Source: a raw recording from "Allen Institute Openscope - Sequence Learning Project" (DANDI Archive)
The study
Head-fixed mice on a running wheel passively watch three 2 s greyscale natural movie clips (A, B, C) while two-photon microscopy images four visual cortical areas at two depths each. Random-order sessions come before and after training with repeated A-B-C. The project asks whether cortical neurons come to predict a learned sequence, and whether this is common to several areas.

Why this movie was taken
It is one excerpt of many, not chosen for its content, and may be uneventful. Awake female mouse 686385 (158 days, Cux2-CreERT2;Camk2a-tTA;Ai93), area PM, 175 µm deep, 66 min into a training session, in the random-order part after 500 A-B-C repeats. GCaMP6f in upper-layer excitatory neurons brightens when a cell fires. Left: fluorescence. Right: same field, dF/F over each pixel's clip median, 0% black to +42% white; flickering speckle is noise. 142 frames, about 0.42 s apart (4 raw frames averaged), smoothed, motion-corrected; 1.2 µm pixels. Running speed 0 throughout. 2 s stimuli (- is grey screen), back to back from -1.2 s: - A - A - A C C B - B B - B C A A - C C C - C A C - - - - C A (last onset 58.8 s).

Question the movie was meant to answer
Which cells, if any, change in brightness, when, and is there any relation to the clips or grey screen?

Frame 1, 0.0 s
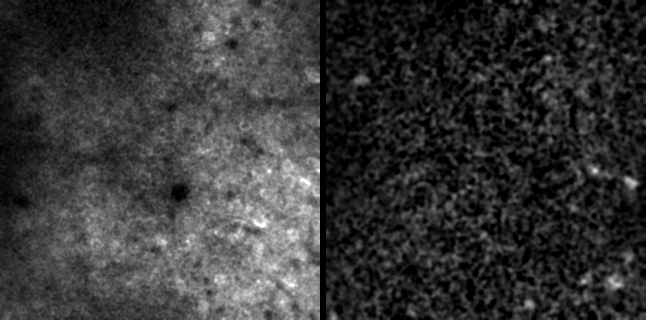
Layer 2/3 excitatory neurons in PM, a higher visual area, are firing sparsely, as is usual for this layer in awake cortex, although the diffuse signal around them is about 9% above its usual level. These pyramidal cells receive input from V1, other cortical areas and thalamus, and local inhibition keeps most of them silent at any moment. When one fires, calcium enters through voltage-gated channels and binds GCaMP6f, so brightness rises within about a hundred milliseconds and then decays over several hundred more; a brief burst should therefore span only a frame or two here. Single spikes are often missed in mice of this genotype [PMC8060029], so visible events are probably bursts.

The indicator fills a dense mesh of dendrites and axons, with faint ring-shaped somata whose nuclei largely exclude it, while unlabelled blood vessels probably make the round dark gaps and the shadowed corner.

The mouse is stationary and the screen has been grey for 1.2 s, with clip A due at 0.8 s. Even so, a few compact sites exceed their own medians: two near the edge of the brighter side, a small cluster below them, and an isolated site far across the field. These are probably active somata or dendrites, either spontaneous or carrying over from the preceding stimulus. The test is whether particular cells respond repeatedly to A, B, C or grey now that order is random, after 500 A-B-C repeats.

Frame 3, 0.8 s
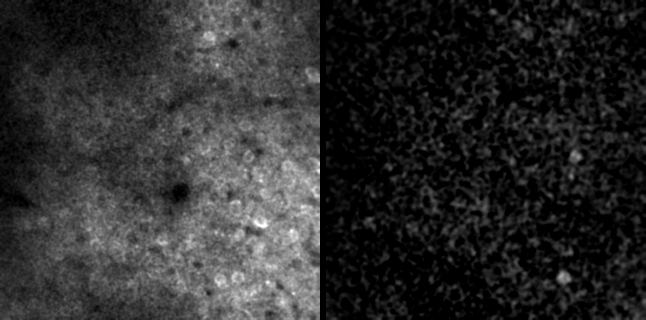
Firing stays sparse through the end of the grey period, and a different handful of neurons is lit in each frame. At 0.4 s one soma-sized site near mid-field is strongly bright, and it is back to baseline by 0.8 s. That fits a brief spontaneous burst, as nothing on the screen changed. At 0.8 s two ring-shaped somata on the brighter side of the field, far from that cell, sit above their medians. An equally distinct ring beside one of them does not, so these two have probably fired. Clip A starts only at 0.8 s, leaving little time for a visual response to build up, so this is more likely grey-period activity.

The diffuse signal of the surrounding dendrites and axons is falling from its high level at 0.0 s, which points to waning shared input. The resting pattern of somata is unchanged across these frames, so the bright sites are unlikely to be structures moving into focus.

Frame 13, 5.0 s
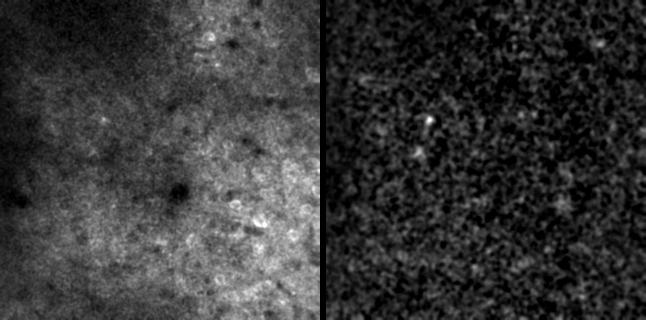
Different PM neurons fire in brief, sparse bursts through clip A (0.8-2.8 s), grey (2.8-4.8 s) and the start of the next A, with no clear clip-locked group. During A, a soma on the dimmer side is active at 1.7 and 2.1 s. At 2.1 s several smaller sites and an elongated process at the edge also light up, probably dendrites or axons. Another soma, near the large round vessel, fires at 2.5 s, late in A, and fades as grey begins. In grey, one soma below mid-field is lit at 3.4 s, and the dim-side soma fires again at 4.2-4.6 s, so it is not selective for A. One of the two somata noted at 0.8 s is weakly raised at 2.9-3.8 s, which hints at a grey preference.

Diffuse neuropil signal sinks to about 11% below its median by 4.6 s, then jumps to 9% above it at 5.0 s, 0.2 s into A. A change this large in one frame, with the soma pattern unmoved, suggests synchronous input to many cells at once. Two compact dim-side sites newly bright then may be early A responses.

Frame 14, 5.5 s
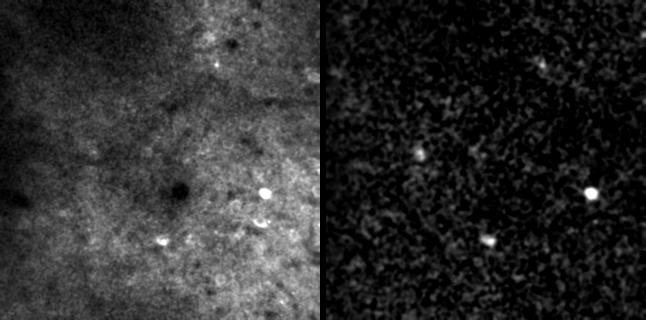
Two PM neurons fire strongly 0.7 s into the second clip A, while most of their neighbours stay silent. Both soma-sized sites were near baseline at 5.0 s. The stronger one now saturates the dF/F scale and looks filled rather than ring-shaped, probably because a burst of spikes loaded the cell with calcium, though glare and smoothing may also hide the nucleus. Movement is an unlikely cause, since a bright crescent-shaped soma nearby shows almost no dF/F rise and the resting soma pattern is unchanged.

Of the two compact dim-side sites lit at 5.0 s, one has returned to baseline and the other persists, so that cell probably kept firing. A smaller compact site in the upper part of the brighter side is newly and more weakly raised. Diffuse neuropil signal has fallen again, so its jump at 5.0 s was brief and not a sustained response to A.

The timing fits a visual response to A, but none of these cells was active in the first A. Unreliable responses or spontaneous bursts are both possible.

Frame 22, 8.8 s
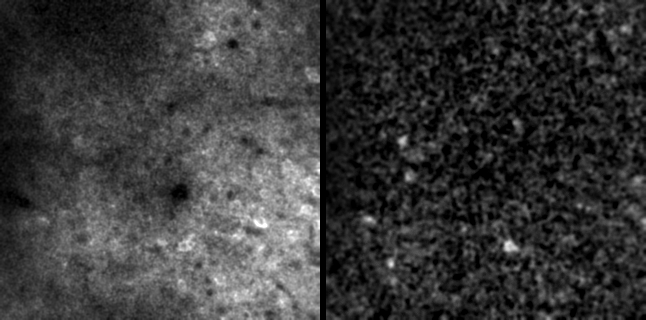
PM stays sparse as the second A gives way to grey (6.8-8.8 s), with activity passing to new cells rather than building in one group. Both neurons lit strongly at 5.5 s are near baseline by 5.9 s, which suits a short burst and fast GCaMP6f decay. The dim-side site first seen at 5.0 s outlasts them weakly.

At 6.7 s, 1.9 s into A, a ring-shaped soma beside a small dark vessel in the upper part of the brighter side saturates, then is nearly gone by 7.1 s. It could follow a late feature of A or be spontaneous.

Grey leaves the field almost silent at 7.6-8.4 s, with neuropil signal about 7-12% below its median. At 8.8 s, as the third A begins, it jumps to 11% above, and one ring-shaped soma and several dim-side sites light up. The similar jump at 5.0 s also fell within half a second of an A that followed grey, so an onset response is possible. However, the signal was nearly as high at 0.0 s, well into grey, so spontaneous synchrony remains an equal candidate.

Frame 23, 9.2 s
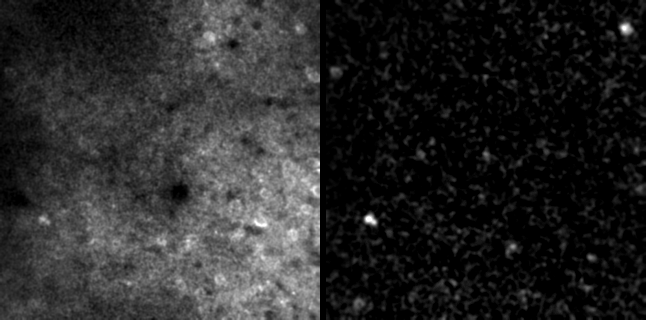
Two PM neurons now fire strongly while the broader activity of 8.8 s collapses. One soma-sized site on the dim side was already raised at 8.8 s and now saturates; another, in the upper corner of the brighter side, goes from faint to bright. Both also stand out as compact bright bodies in the raw fluorescence, so calcium has probably climbed through a burst of spikes. The ring-shaped soma lit at 8.8 s has dropped to a weak remnant and its companions are near baseline, consistent with brief firing and GCaMP6f decay. Neuropil signal has fallen by about 11% across the field within one frame, so its rise was again brief.

The third A began at 8.8 s. Now 0.4 s into it, a visual response is possible, but the dim-side cell's early start suggests its activity began before A could drive it. The corner cell is the better candidate, and needs repeats.

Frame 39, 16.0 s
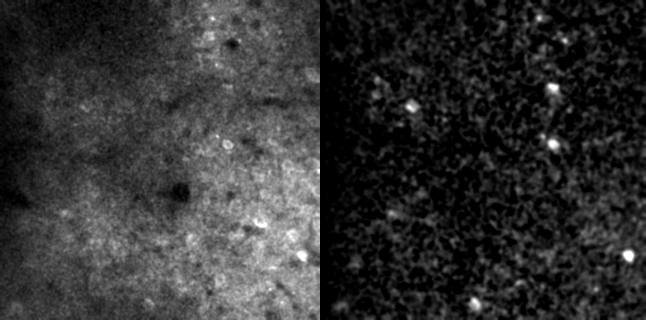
PM neurons reach their densest firing so far during the first B (onset 14.8 s), after late A and two Cs in which only a few cells fire at once. The upper-corner cell is quiet by 9.7 s, when three other somata on the brighter side fire together, 0.9 s into A; they could follow a later moment of the clip, and all are gone by 10.1 s. Two neighbouring dim-side neurons fire at 12.6 s, late in the first C. At 13.4 s, 0.6 s into the second C, the two compact dim-side sites that lit at 5.0 s in A light again, so neither fires only in A; most of the field is silent at 13.9 s.

At 14.7 s, around the C-to-B transition, diffuse neuropil signal rises and a different dim-side soma lights. It is at baseline by 15.1 s and weakly raised again at 16.0 s. Then, 1.2 s into B, at least five sites are bright. One is a clear ring-shaped soma, a second is flattened, and another is saturated and filled, so several neurons have probably fired strongly.

B may recruit them, alone or with a synchronous input, as neuropil signal has risen too. The B at 18.8 s will test repeatability.

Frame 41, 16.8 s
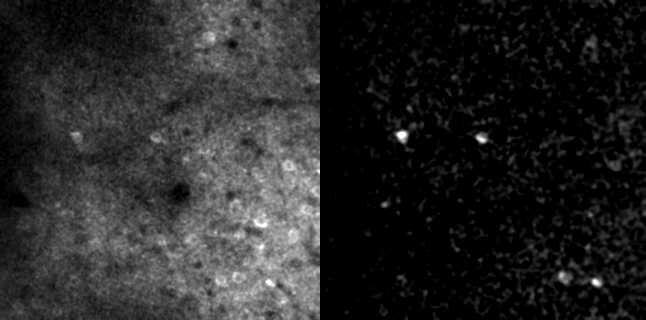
PM's dense activity during B does not last: firing passes to other neurons within one frame, then thins as B ends at 16.8 s. Of the five bright sites, four are near baseline at 16.4 s. The fifth, near the lower border, stays just as bright at 16.4 s, so its cell probably kept firing, and is gone by 16.8 s. The saturated cell's loss within 0.4 s implies a short burst and fast indicator decay.

At 16.4 s a ring-shaped soma and several weaker sites are raised, and the ring fades by 16.8 s. Two somata, one on the dim side and one at mid-field, then stand out in both raw fluorescence and dF/F, probably after bursts late in B; grey begins too late to have driven them. A compact site beside a dark streak brightens at 16.4 s and further at 16.8 s, suggesting continued activity in a small soma or dendrite.

Neuropil signal, 7% above its median at 16.4 s, falls about 10% by 16.8 s while the soma pattern stays put, so shared input has probably dropped. This turnover weakens my idea that B recruits one group, though cells tuned to successive moments of B remain possible.

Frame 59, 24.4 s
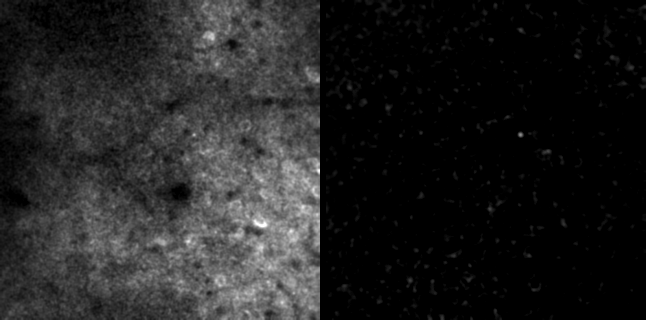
PM's dense firing in the first B does not recur as a whole in either later B, but one of its members does. The soma near the lower border that was lit 1.2-1.6 s into the first B fires strongly again at 20.2 s, 1.4 s into the second. Other cells surround it: one at 19.8 s and a different dim-side soma at 20.6 s. In the third B that soma stays quiet and others fire in turn, one at 21.4 s, a ring-shaped soma at 21.9 s, then three more with it at 22.3 s and a pair near the lower border at 22.7 s. The ring encloses an indicator-poor nucleus in dF/F, supporting a real somatic calcium rise; it lasts two frames and is gone by 22.7 s. One of the 22.7 s cells was weakly raised late in the first B, so it too may follow late B. The repeats are few and could be chance.

Grey now holds somata nearly silent, with one point smaller than a soma at 24.4 s, perhaps a dendrite or noise. Neuropil signal sinks to about 13% below its median at 23.5 s, as in mid-to-late grey before, having also been low from 17 s until the second B began. Loss of clip-driven synaptic input could explain this repeated pattern, but it has also been high in grey, at 0.0 s.

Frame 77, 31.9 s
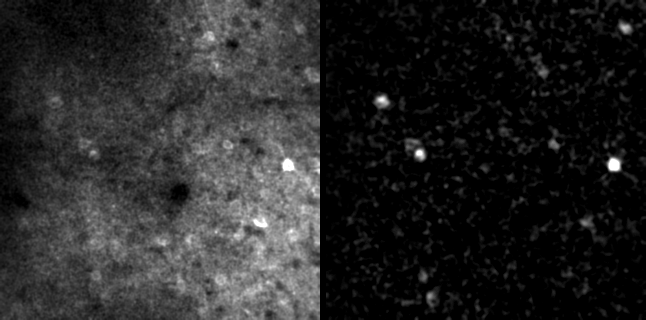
PM gives strong evidence of a clip-related response: the same neurons fire in the same order in two consecutive presentations of A. In the A at 28.8 s, the upper-corner neuron and a dim-side soma light within the first frame, 0.2 s in; a third soma, near the edge of the brighter side, follows and peaks at 29.8 s, 1.0 s in. All three are near baseline at 30.7 s. In the A at 30.8 s, the corner cell and dim-side soma return at 31.1 s, 0.3 s in, and the third is silent until now, 1.1 s in, when it saturates. The drop between and the matched delays argue against drift or one long calcium decay; each cell probably answers its own moment of the clip. In mouse V1, natural movies likewise evoke sparse firing at precise moments that vary in strength [PMC8397750].

The corner and third cells are the ones lit 0.4 and 0.9 s into A at 8.8 s, and the dim-side soma was active in A at 5.0-5.9 s but also once in C. Another dim-side neuron joins only now.

B at 24.8 s evokes little somatic firing. Late in C, at 28.2 s, one compact mid-field site saturates. Neuropil signal is steadier than before, staying within about 4% of its median. The tiny point at 24.4 s reappears in the same place at 25.6 and 30.7 s, so I now favour a small process over noise.

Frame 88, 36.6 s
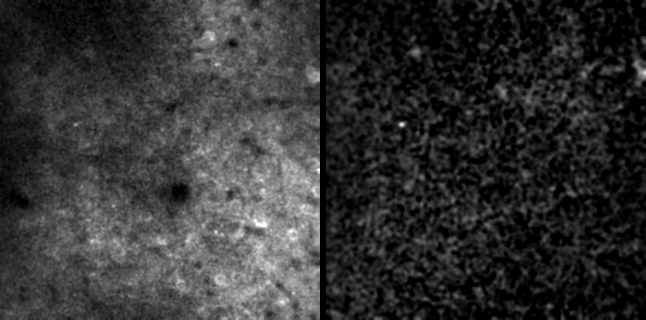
PM's A-associated neurons fall silent before the second A ends: all four sites from 31.9 s are near baseline by 32.8 s. Other cells then fire in order with nothing on the screen. At 33.2 s, 0.4 s into grey, a soma in the upper corner of the dim side leads, with a second above mid-field beginning. At 33.6 s both strengthen and a third, a large soma in the upper part of the brighter side, saturates; all three stand out in the raw fluorescence, so these are probably true bursts. Two further somata light at 34.0 s. The strongest outlasts the others and is lost by 34.9 s, so it probably carried more calcium or fired longer. Grey therefore does not always silence the layer. An offset response, a prediction of B after A or spontaneous firing could each explain one such case.

Neuropil is slightly low late in grey, then rises from 0.5 s into C to 7% above its median at 36.6 s, fitting clip-driven input. C evokes little somatic firing: one of the grey-period sites is weakly raised again at 35.7 s, then at 36.1 s, 1.3 s in, the mid-field site that saturated 1.4 s into the previous C is faintly raised. A tiny process and an edge soma follow at 36.6 s.

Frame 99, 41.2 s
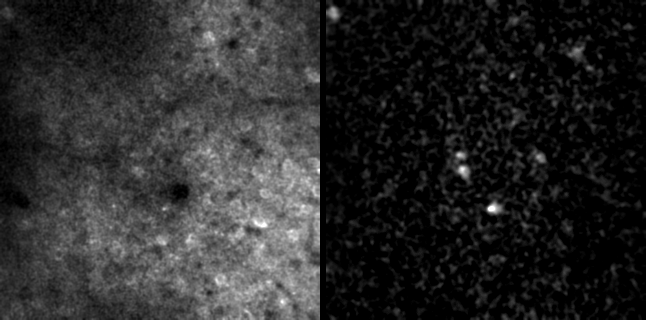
PM repeats a response to C: the compact mid-field site saturates 1.4 s into the second C of this run (38.2 s), fades, then saturates at the same place 1.5 s into the third (40.3 s). It also fired at 28.2 s, 1.4 s into an earlier C, and faintly at 36.1 s, 1.3 s into the first of this run. Four Cs with one delay make chance unlikely, so a small soma or dendrite is probably tuned to a late moment of the clip, with variable strength. It did not fire in the Cs at 10.8 and 12.8 s. A dim-side soma is also lit about 1.0 s into the last two Cs, at 37.8 and more strongly at 39.9 s.

Other cells do not share this timing. A ring-shaped soma below the large round vessel fires at 38.7 s as one C ends, several weaker sites and an edge cell at 39.5 s, and a far dim-side soma at 40.3 s.

At 41.2 s, 0.4 s into grey, the mid-field site is still weakly raised while a neighbour and another soma are bright. The soma in the dim side's upper corner is lit again, at the same delay at which it led the firing in the grey at 32.8 s. It is not the A-associated cell, which lies in the opposite upper corner and is silent. Neuropil has fallen back to near its median.

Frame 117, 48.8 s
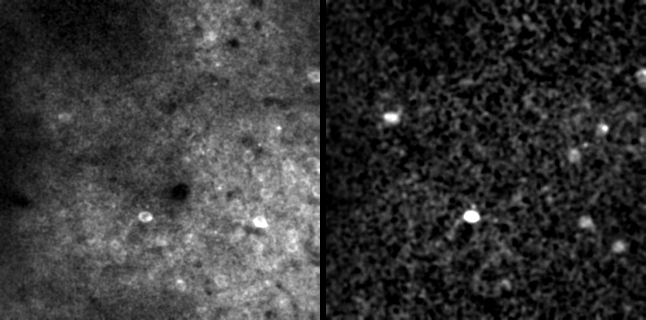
PM now replays three stimulus-related patterns in turn. In grey, the somata that fired at 33.2-34.0 s fire again from 41.2 s, with the large upper soma saturating at 41.6 s, 0.8 s in, as before; calcium also fills its proximal dendrites, so this is a strong burst in a pyramidal cell. Two other members, weak the first time, are now bright. The group fades by 42.9 s except for its corner member, while an edge process lights at 42.4 s.

C then leaves the field quiet at 43.7 s, 0.9 s in, but the mid-field C site saturates at 44.1 s, 1.3 s in. In the next A, the upper-corner and dim-side somata light at 45.0 s, 0.2 s in, and the third A cell follows and peaks at 45.8 s, 1.0 s in, the same order as in the As at 28.8 and 30.8 s. A small upper site joins 0.6-1.0 s in. In the C at 46.8 s the mid-field site answers only weakly, 1.5 s in. Repeated timing across random order favours visual drive over spontaneous bursts.

At 48.8 s, as that C ends, a ring-shaped soma below the round vessel and a dim-side soma saturate while neuropil rises to about 10% above its median. The ring-shaped soma also fired at the end of a C at 38.7 s, so late C may drive it. The crescent-shaped soma fills out with about 30% dF/F, so it has probably fired too.

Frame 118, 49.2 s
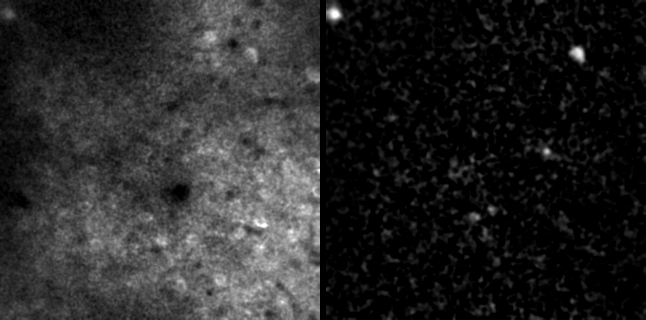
PM's grey-onset neurons fire for a third time as grey begins, while the broad rise of 48.8 s collapses within one frame. Now 0.4 s into grey, the soma in the dim side's upper corner and the large soma in the upper, brighter part of the field are strongly raised and visible in the raw fluorescence. Both fired at this stage of the grey periods at 32.8 and 40.8 s, so a response to the end of a clip is now the likeliest explanation. The earlier greys followed A and C and this one follows C, so the preceding clip does not fix it; the greys at 2.8, 6.8, 16.8 and 22.8 s did not evoke it, so brain state may gate it. Neither is the A-associated cell, which lies in the opposite corner and is quiet.

The ring-shaped soma that saturated at 48.8 s falls to a faint remnant and its dim-side partner nearly disappears, as expected of short bursts and GCaMP6f decay. The crescent-shaped soma also returns to its resting outline. Neuropil drops about 11% with the soma pattern unmoved, so a synchronous input has probably ended. A small mid-field site, perhaps a dendrite, is newly raised.

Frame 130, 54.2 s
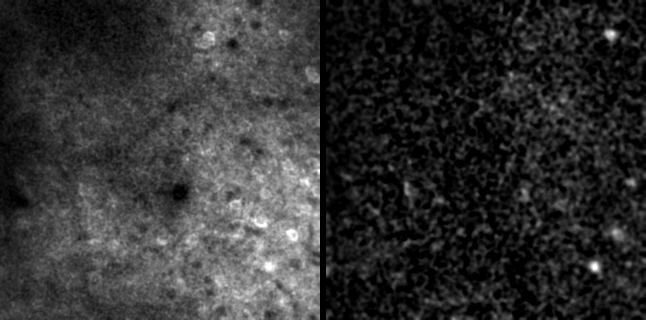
PM completes its grey-onset response and then drifts into sparse, unlocked bursts through more than 5 s of unbroken grey. At 49.6 s, 0.8 s into grey, the soma above mid-field joins the two lit at 49.2 s, the same third member and delay as in the grey at 32.8 s; all fade by 50.4 s. The greys that follow at 50.8 and 52.8 s bring no image change and do not recruit this group, which fits a response to a clip's end and not to grey itself.

A soma near the dim side's upper corner fires at 50.4 s, two neighbouring somata at 50.9 s, and at 51.7 s a persistently bright soma high on the brighter side saturates and fills in the raw fluorescence. It also fired at 46.7 s, late in A; it is a different cell from those lit at 6.7 and 38.7 s. Single somata follow at 53.0 and 53.8 s, so these neurons do not need a changing image to fire.

Neuropil rises at 50.9-51.7 s, falls by 52.5 s and is up to 7% above its median now, larger swings than during the clips just before. With the screen constant and the mouse still, fluctuating brain state is the likelier cause. At 54.2 s two compact sites on the lower brighter side are active, and weaker ones elsewhere.

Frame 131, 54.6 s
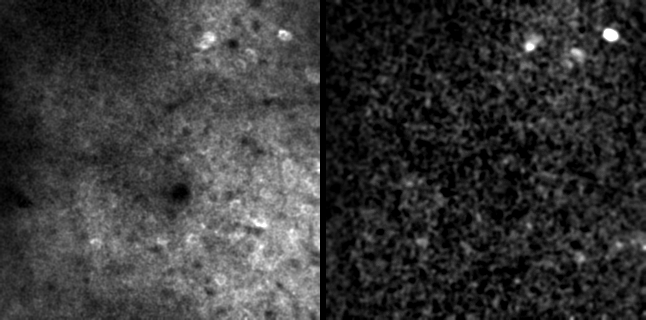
PM neurons fire as a loose cluster in the upper, brighter part of the field, nearly 6 s after the last clip ended, so this is internally generated activity or a change in arousal, not a clip response. The strongest cell, a neighbour of the A-associated corner neuron, was already raised at 54.2 s. It now saturates and stands out in the raw fluorescence, so it probably kept spiking and added calcium.

A compact spot beside the soma that saturated at 51.7 s also lights up, possibly a small neighbouring soma or dendrite, and that soma is itself weakly raised. Two adjacent rings nearby rise more weakly; one lies where the strongest grey-onset soma sits, so it is not confined to clip endings. Neuropil reaches 10% above its median at the same moment, so the cluster may belong to a synchronous event.

The compact lower site active at 54.2 s is lost within one frame, as is a weaker ring near it, consistent with short bursts and GCaMP6f decay. Grey continues past 54.8 s with no visible boundary, so anticipation of a clip is possible but untestable from this one event.

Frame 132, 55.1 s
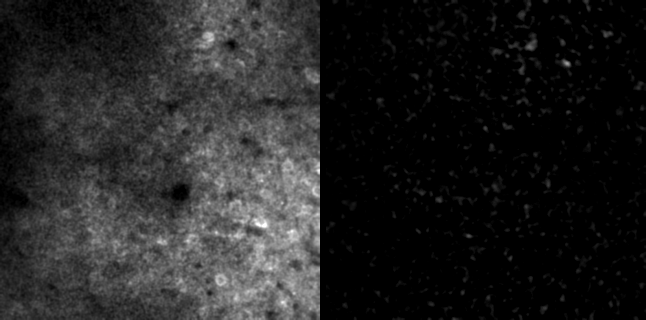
PM's loose cluster of activity breaks up within one frame, and the field falls nearly silent with the screen still grey. The strongest cell, raised at 54.2 s and saturated at 54.6 s, is back near baseline and no longer stands out in the raw fluorescence. Its build-up over two frames favours a real burst, and its loss suits fast GCaMP6f decay once spiking stops. The compact spot beside the persistently bright upper soma leaves only a weak trace. Of the two adjacent rings, the stronger fades, while a small site at the fainter one persists, perhaps through slower clearance or a little more spiking.

Neuropil signal drops about 16% across the whole field at the same moment. The resting pattern of somata does not change, so a synchronous loss of synaptic input is more likely than a shift of focus. One grey period simply follows another at 54.8 s, so no image change explains this collapse.

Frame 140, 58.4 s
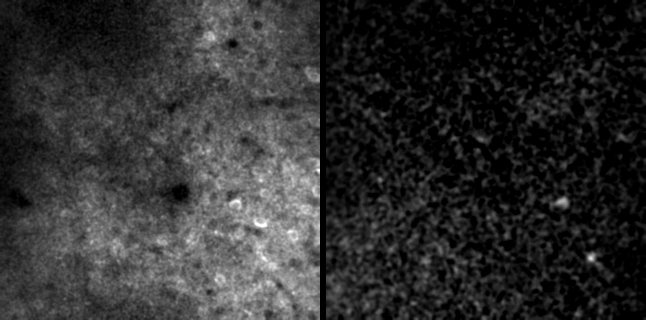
PM falls nearly silent late in the long grey period, then regains diffuse activity as clip C starts at 56.8 s. At 56.3-56.7 s neuropil is 10-12% below its median and no soma is convincingly active. At 57.2 s, 0.4 s into C, neuropil rises broadly by about 11% and stays up, becoming strongest on the dim side by 58.4 s. This fits clip-driven synaptic input, matching the rise during C after 34.8 s, although equally large jumps have occurred in unbroken grey.

One soma, faintly raised at 57.2 and 58.0 s, brightens clearly at 58.4 s in both dF/F and raw fluorescence, so it probably keeps firing through C. A compact lower site, perhaps a small soma or dendrite, lights only then.

The mid-field site that answered late in the Cs between 26.8 and 46.8 s stays silent here, 1.2-1.6 s in, and so does the dim-side soma that fired about 1 s into several of them. A faint mid-field site lies beside it and is a different structure. The clip still reaches PM, but the selective response has lapsed, as it was absent in the Cs at 10.8 and 12.8 s; a change of brain state could account for both.

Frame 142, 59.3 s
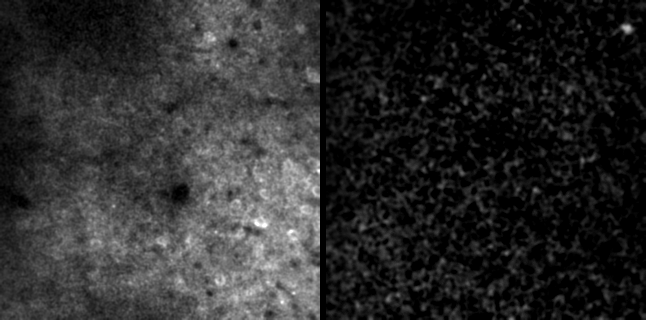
PM ends the excerpt with its A-associated corner neuron beginning to fire again as the last A starts. The soma in the upper corner of the brighter side is faintly raised at 58.8 s, as A begins, and stronger now, 0.5 s in, also appearing in raw fluorescence. It is the same cell that fired 0.2-0.6 s into the As at 8.8, 28.8, 30.8 and 44.8 s, so this is probably its A response, though much weaker than in the middle three. Its dim-side companion, which joined it within 0.3 s in those three, is silent. The third cell would be due about 1 s in, after the excerpt ends.

Both sites bright at 58.4 s are near baseline by 58.8 s, when a different soma, lower in the field, lights as a second ring beside one visible throughout. It has probably fired late in C, because A is only starting, and its loss by 59.3 s suits a short burst.

Neuropil falls slightly although A is playing, so it does not simply follow the clips. Selective firing to A, to late C and to the end of a clip was clearest between about 27 and 50 s and weak or absent on either side.

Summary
Layer 2/3 pyramidal neurons in PM integrate input from V1, other cortical areas and thalamus, while local inhibition is known to keep most silent. Spikes admit calcium, so a GCaMP6f-labelled soma brightens quickly and then fades. Here usually none to two somata were clearly lit at a time, occasionally five to seven, mostly for one to three frames. Until about 25 s bursts passed between cells with few repeats, and the dense firing 1.2 s into the first B mostly did not recur. From about 27 to 50 s particular cells answered A, late C and the end of a clip at fixed delays. In the grey that followed, bursts were again unlocked. Diffuse neuropil signal jumped by 10-20% within a frame at 5.0, 8.8, 54.6 and other times, but was steadier between 27 and 48 s. The soma pattern stayed aligned and equally sharp, so focus shifts explain little.

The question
Yes: some cells follow the stimuli. Firing patterns in repeats of one stimulus resembled each other more than those of different stimuli (p < 0.001 on shuffling labels), and shifting the schedule removed this. For A, the upper-corner soma of the brighter side fired 0.2-0.6 s in and a second soma near the edge about 1 s in, in four As (8.8, 28.8, 30.8, 44.8 s); a dim-side soma joined in the last three, and also fired in A at 4.8 s and once in C. The corner cell was rising again as the excerpt ended. For C, a compact mid-field site fired 1.3-1.5 s in, in six consecutive Cs (26.8-46.8 s), two of them weak, but not at 10.8, 12.8 or 56.8 s. For grey, at least three somata fired 0.4-0.8 s after clips ended at 32.8, 40.8 and 48.8 s, but not after four earlier clips. B evidence is weak: one soma repeated in two of four. Learned prediction cannot be tested here.

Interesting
1. The grey-onset group fired after both A and C, and not when grey followed grey. It could be an offset response, or a signal that an expected clip is missing. I am confident of the repeats, and the cause is a guess. Compare clip endings before and after training, and after each clip.

2. Selective responses appeared when neuropil fluctuated least. In mice, engagement suppresses slow cortical fluctuations [PMC7758730], and in monkey visual cortex coding improves when activity is desynchronised [PMC5670198], so arousal may have risen while the mouse sat still. The jumps could instead be abnormal synchronous events, reported in one of seven mice of this genotype [PMC5604087]. I am confident of the coincidence, from one episode, and unsure of the cause. Test with pupil video, unaveraged frames and field potentials.

3. The crescent-shaped soma stayed bright with little dF/F, yet rose about 30% at 48.8 s. It could express more indicator, hold higher resting calcium or be unhealthy. Its brightness is certain, its cause unknown. Test with a z-stack, trace analysis across sessions and post-hoc histology.

